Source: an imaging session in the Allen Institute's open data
# Inhibitory neurons in visual cortex climb while a picture stands still, and fall when it changes

A picture that does not move might be expected to drop out of visual cortex within a second or two. In this running mouse, the inhibitory neurons of the primary visual area (V1) did something else. Each new pattern of stripes excited them briefly and then left most of them quieter than before. They then climbed for ten seconds or more while nothing happened on the screen.

All that time they carried a detailed record of the pattern. Deep cells reported where the stripes lay. A group near the surface mostly ignored position and was held down by horizontal stripes. The mouse, early in training, almost never reported a change by licking, yet its legs reacted to most of them.

## The circuit and the experiment

Inhibitory interneurons control how strongly cortex responds to its inputs. From other work, parvalbumin (PV) cells inhibit the cell bodies of excitatory neurons, and somatostatin (SST) cells inhibit their dendrites. VIP cells and SST cells inhibit each other. Layer 1, at the surface, has its own sparse set of interneurons. Here all inhibitory classes carried the calcium indicator jGCaMP8s, so any class name given to a recorded cell is a guess.

A two-photon microscope followed a column of V1, 400 µm wide, for an hour at about 11 images per second. It yielded 419 distinct cells at seven depths from 38 to 280 µm, spanning layer 1 and layer 2/3. An eighth, deeper plane was too contaminated to use. "Upper" below means 38–116 µm (166 cells), and "deep" means 252–280 µm (120 cells). Activity is the percentage rise in fluorescence above a cell's baseline (ΔF/F), and differences are given in percentage points.

The mouse, a female aged three and a half months, was head-fixed on a running disc. A stationary grating stayed on the screen and switched between vertical and horizontal 353 times, typically every 8.5 s. Licking within a second of a switch earned water, and after ten misses the next switch brought a free drop. On sham trials the moment for a switch passed with no change. Later training stages flash their pictures for a quarter of a second, so this early stage offers a rare view of prolonged, steady vision.

Each orientation came in two versions, half a turn apart. This should leave the orientation intact and shift the light and dark stripes, so I call the difference stripe position. The images were not available to confirm it. The labels vertical and horizontal follow the usual display convention.

The mouse mostly sat for the first 18 minutes and then ran for 82% of the remaining time. Visual results refer to running unless stated otherwise.

## The mouse brakes at changes it does not report

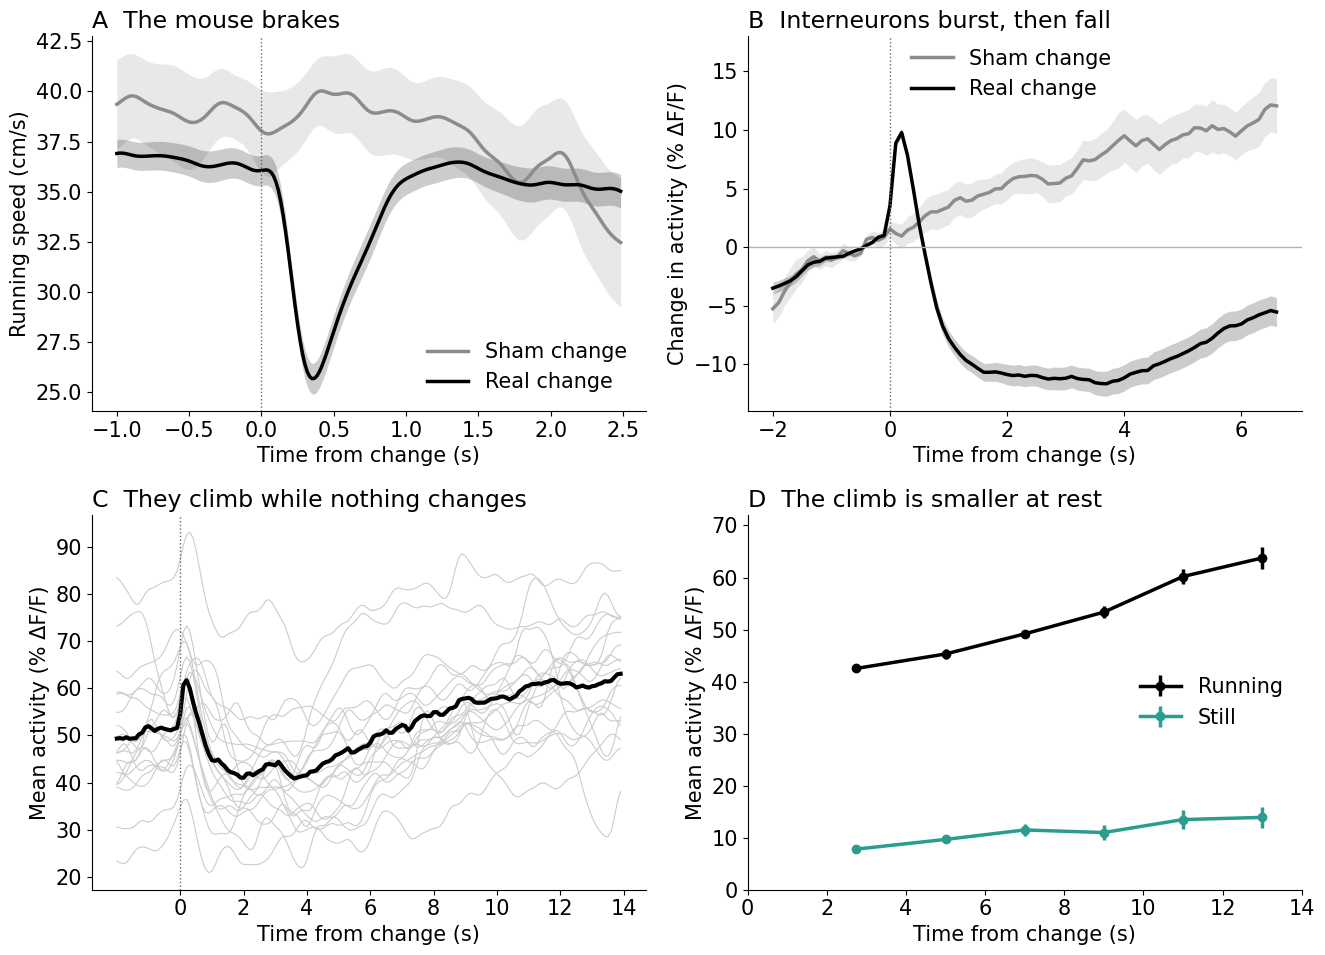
*Running speed (A) and mean activity (B) around real and sham changes. C shows 19 long gratings and their mean. D compares running with stillness. Bands and bars are standard errors.*

The mouse licked in time for only 9 of 322 test changes. Of the 24 water drops delivered once it had taken to running, nearly all of them free, just one was followed by a recorded lick within 3 s. It often stopped after a drop, though, so the sensor may have missed some licks.

Its visual system was nonetheless steering its behaviour. At changes with neither water nor licking, mean speed fell from 36 to 26 cm/s in 0.35 s and recovered within a second. The mouse slowed by more than a tenth at 82% of 164 such changes, against 19% of 26 sham changes. The typical slowing shrank from 34% in the first third of these trials to 17% in the last.

This may be an innate pause that habituates, or one learned from changes that brought water. Either way, the neural signals below belong to an animal that was seeing the stimulus but not performing the task.

## A change resets a slow climb

A change first produced a burst. Within 0.35 s, 69% of cells were significantly more active. The burst peaked at about 0.15 s from 90 µm downwards, and at about 0.35 s in layer 1.

The longer-lasting effect was a fall. Between 1 and 2.5 s after the change, 67% of cells were below their earlier level and only 15% were above it. Mean activity dropped by 11 points from a starting level of 53%. Layer 1 was the exception, with no net fall.

Braking did not cause the fall. Its size was unrelated to how hard the mouse braked, and 152 spontaneous slowdowns were followed by no fall. The fall also appeared in 65% of cells when the mouse sat still.

Deep cells began to climb after about 1.5 s, and upper cells after about 4 s. Nineteen gratings lasted more than 14 s while the mouse ran, and activity rose during every one. The mean went from 42% at around 3 s to 61% at around 13 s, while running speed slightly declined. In all, 58% of cells climbed and 13% sank. Sinking cells were common in layer 1 (39%) and almost absent from the deep planes (2–4%). Firing estimated from the calcium signal rose by 48%, which argues against a mere pile-up of calcium. At rest the climb was smaller, from 8% to about 14%.

The climb could be anticipation of the next change. VIP cells in trained mice do ramp up between familiar images (Garrett et al., 2020). This mouse was not performing the task, but it could still have learned the rhythm of the changes.

Recovery from suppression is the simpler account. In brief runs before and after the task, with the screen presumably blank, mean activity was already 51% and 60%. The cells that climbed most also rose most when the gratings ended (rank correlation 0.61). That is weak evidence, since it rests on 17 s, and about one in ten equally short stretches during the task did as well.

A fresh pattern may recruit a suppressive influence, which then adapts. In other work, PV and VIP cells grew more active during a sustained drifting grating while most SST cells faded (Heintz et al., 2022). Fading SST inhibition could release the others here. The few sinking cells are candidates for a fading source, but many lie in layer 1, where SST cell bodies are rare.

## Deep cells hold the position of the stripes

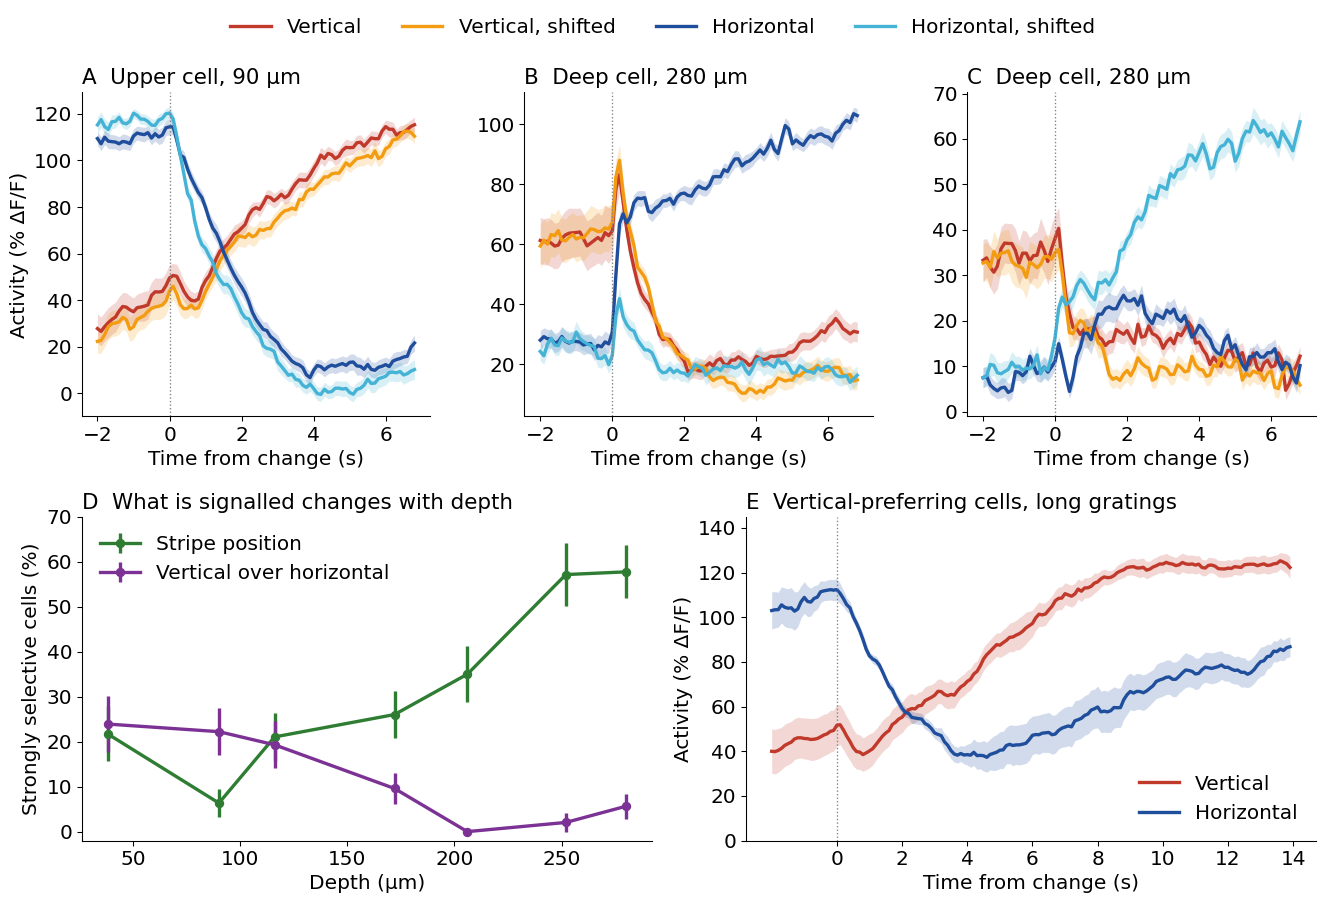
*A–C show three especially selective cells. Levels before time zero reflect the preceding grating, which always had the other orientation. D shows strong selectivity at each depth. E follows vertical-preferring cells through long gratings that were not used to choose them.*

Interneurons, particularly PV cells, are known for broad tuning (Znamenskiy et al., 2024). Yet 4–6.5 s after a change, long after the burst, 87% of these cells distinguished the two positions of at least one orientation. The population identified which of the four patterns was on the screen in all 165 running trials, each tested as an unseen case. Position preferences were stable between the earlier and later halves of those trials (correlation about 0.9). In the few long trials, the signal was nearly undiminished at 14 s.

Strong selectivity, meaning a difference greater than 1.5 times the trial-to-trial standard deviation, depended on depth. It was present for position in 16% of upper cells, 30% of middle cells and 58% of deep cells. The gap held among cells of similar signal quality. It also held after discounting the glow of surrounding axons and dendrites, the neuropil (22% against 52%).

The deep cells owed this advantage to both larger and steadier signals. Their typical difference between positions was 17 points, against 13 for upper cells, and their trial-to-trial standard deviation was 16 points against 25. Orientation also mattered less to them. Position accounted for 85% of a typical deep cell's variation across the four patterns, against 45% for an upper cell.

A possible reason is that deep cells lie closer to layer 4, where input from the thalamus keeps light and dark regions separate. In rabbits, fast-spiking layer 4 interneurons receive dense thalamic input that is precisely aligned in visual space (Bereshpolova et al., 2020). The stripes in the standard protocol are broad, about 12 degrees each. Even a cell that pools its neighbours indiscriminately could sit mostly under one stripe or one edge.

## An upper group is held down by horizontal stripes

Among upper cells, 100 significantly preferred vertical and 31 preferred horizontal. Among deep cells the balance reversed, 33 to 54. Forty-eight cells preferred vertical strongly, and 43 of them lay at 172 µm or above. Only six of the 48 were also strongly selective for position.

The effect was large. Cells picked out in the earlier trials averaged 87% under vertical and 25% under horizontal in the later ones. The neuropil shared the bias but was too weak to supply it in these cells. Its raw brightness differed by 6% between orientations, against 27% for the cell bodies.

These cells did not behave like detectors of vertical stripes. They typically had no burst when a vertical grating appeared, and took about eight seconds to reach a plateau. They were nearly as active without any grating: 98% just after the task, against a plateau of about 110% under vertical in the closing ten minutes. Horizontal stripes pushed them down to 24% in that period, but lost their grip with time. Across seven long horizontal gratings, the group recovered from 42% at about 5 s to 80% at about 13 s.

Their preference thus looks mainly like suppression by horizontal stripes. They resemble VIP cells, which are suppressed by high-contrast gratings and favour faint front-to-back motion, the motion that vertical stripes can carry (Millman et al., 2020). My guess is that many are VIP cells, although nearly a quarter lie in layer 1, where other types dominate. If so, horizontal stripes would leave SST inhibition of excitatory dendrites less restrained for several seconds.

## Horizontal stripes leave a weak map that survives a change of state

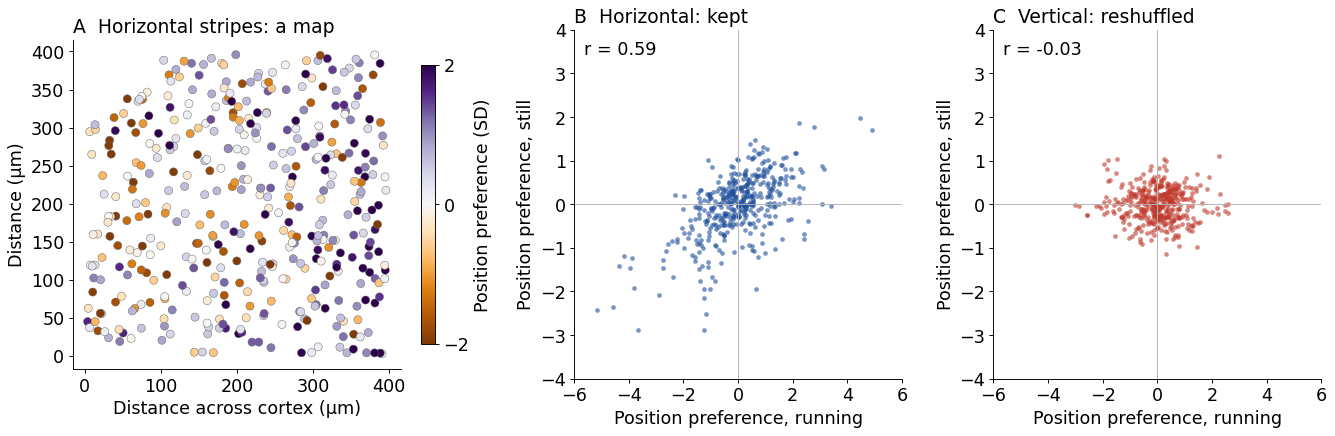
*A shows all cells from above, coloured by which horizontal position they prefer. B and C compare each cell's position preference during running and stillness, in standard deviations (SD).*

Preference for horizontal stripe position changed gradually across the cortex. Among cells with a significant preference, 36% favoured one version in the first third of the field, 61% in the middle and 77% in the last third. The gradient ran the same way at all seven depths. It explained only about a tenth of the differences between cells, so neighbours often disagreed. The neuropil carried a smoother version that may contribute, but the gradient held in the brightest cells. It is probably the imprint of the stripes on V1's map of visual space. Against this simple account, vertical stripes produced almost no gradient among cells.

The two orientations differed in a second way. Horizontal position preferences carried over from running to stillness (correlation 0.59). A readout learned during running identified the position in 48 of 48 still trials. Vertical position preferences did not carry over (correlation −0.03), and the same kind of readout got 28 of 48, close to chance. Vertical position was still represented at rest, though more weakly. A readout learned at rest reached 77%, so the information lay in a different arrangement of cells.

A sideways shift of the eye would explain this. It would move vertical stripes across the retina and leave horizontal stripes where they were, and head-fixed mice shift their gaze mainly sideways (Zahler et al., 2021). This remains a hypothesis, because eye position was not available. Most still trials also came early in the hour, so slow drift of gaze may contribute as well as running.

## Running lifts the sustained signal far more than the burst

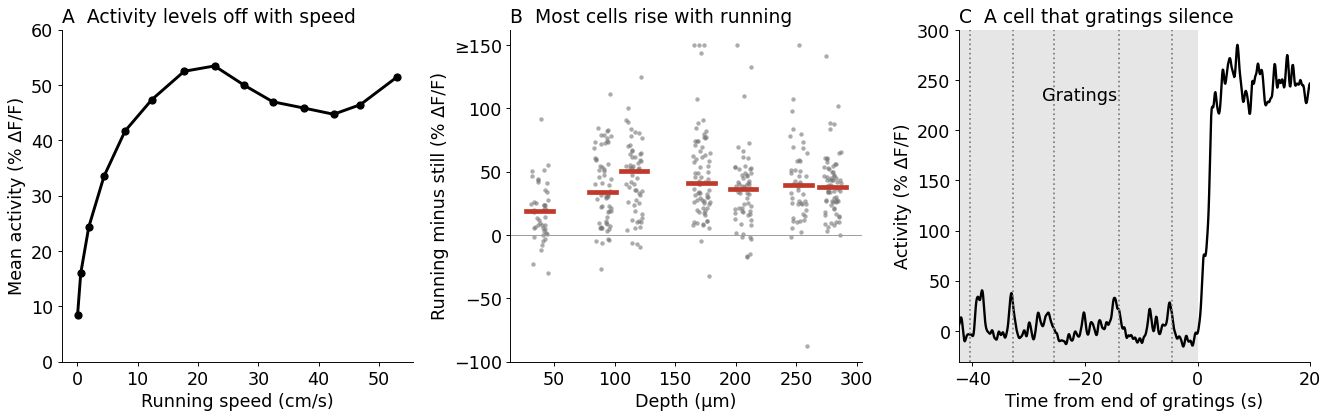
*A shows mean activity against speed. B shows the effect of running on each cell, with medians in red. C follows one unusual cell as the mouse runs at the end of the task; dotted lines mark changes.*

Running was the strongest influence on these cells. In the later part of the session, where runs and rests alternated, it raised activity in 88% of them, with a median effect across all cells of 36 points. Mean activity was 8% at rest, 34% at a walk of 4–5 cm/s and 53% near 20 cm/s. Faster running added nothing. The cells mainly signalled that the animal was moving.

Layer 1 was less affected. There, 61% of cells rose and the median effect was 19 points, against 91% and 39 points below it. Only 12 cells in the whole column fell significantly. Just five of those also dimmed in raw fluorescence, so the rest may reflect over-correction for the brightening neuropil.

Running did not amplify everything alike. The burst after a change was about the same during running and rest, 8.6 against 7.9 points, though in estimated firing it was nearly halved at rest. The sustained orientation differences shrank much further at rest, to about a sixth of their running size. Identification of the four patterns fell from 100% to 84%.

Running is known to raise the activity of VIP, SST and PV cells alike during visual stimulation (Pakan et al., 2016). This session suggests a division of labour. The burst may be driven by incoming visual signals strong enough to work in any state. The sustained signal may need the extra depolarisation that comes with running. Arousal and movement cannot be separated here, and calcium imaging may understate differences at low firing rates.

## Shared fluctuations follow cell group more than distance

Cells also fluctuated together in ways that the grating and running speed did not explain. These correlations fell only gently with sideways distance. Within a plane they averaged 0.19 for cells under 50 µm apart and 0.14 for cells over 300 µm apart. Depth mattered somewhat more. Cells nearly above one another, but more than 100 µm apart in depth, correlated at only 0.11.

Group membership mattered most. The strongly vertical-preferring cells correlated with each other at 0.31, and still at 0.30 when over 300 µm apart. Their correlation with other upper cells was 0.15. They fluctuate as a group scattered among other interneurons. A shared long-range input or electrical coupling within a cell class could produce this, as could a common sensitivity to unmeasured eye movements or arousal.

## Three unusual cells

One cell at 252 µm was an extreme case of suppression by a picture. During running it was silent a few seconds after each change, and crept up to 53% by about 13 s in the long trials. When the gratings ended, it rose within about three seconds to 240% and stayed there, although it had averaged only about 90% before they began. At rest it was often highly active even under gratings. It was the cell most reduced by running, by 87 points. Gratings may drive a strong inhibitory input to it, which running strengthens.

A cell at 116 µm ran opposite to the upper group around it. Under one horizontal pattern it swelled to about 300% at 4 s and then began to fade. Under one vertical pattern it sat near 5%. Its time course mirrors the suppression of the vertical-preferring cells, as would be expected of a cell that helps impose it.

A cell at 172 µm preferred rest under all four patterns. During running its raw brightness fell by 15% while the surrounding tissue brightened by 14%. Some molecular subtypes of interneuron are known to favour quiet states (Bugeon et al., 2022). Such cells were rare in this sample.

## What this session adds

In one mouse on one day, the level of inhibitory activity in V1 depended on whether the animal was moving, which pattern it faced and how long that pattern had been there. The brief response to change was only a small part of this. Because the mouse was not performing the task, the slow climb probably needs no skill at it. Ramps seen in trained animals may be built partly on recovery from suppression, an idea that following the same cells through training could test.

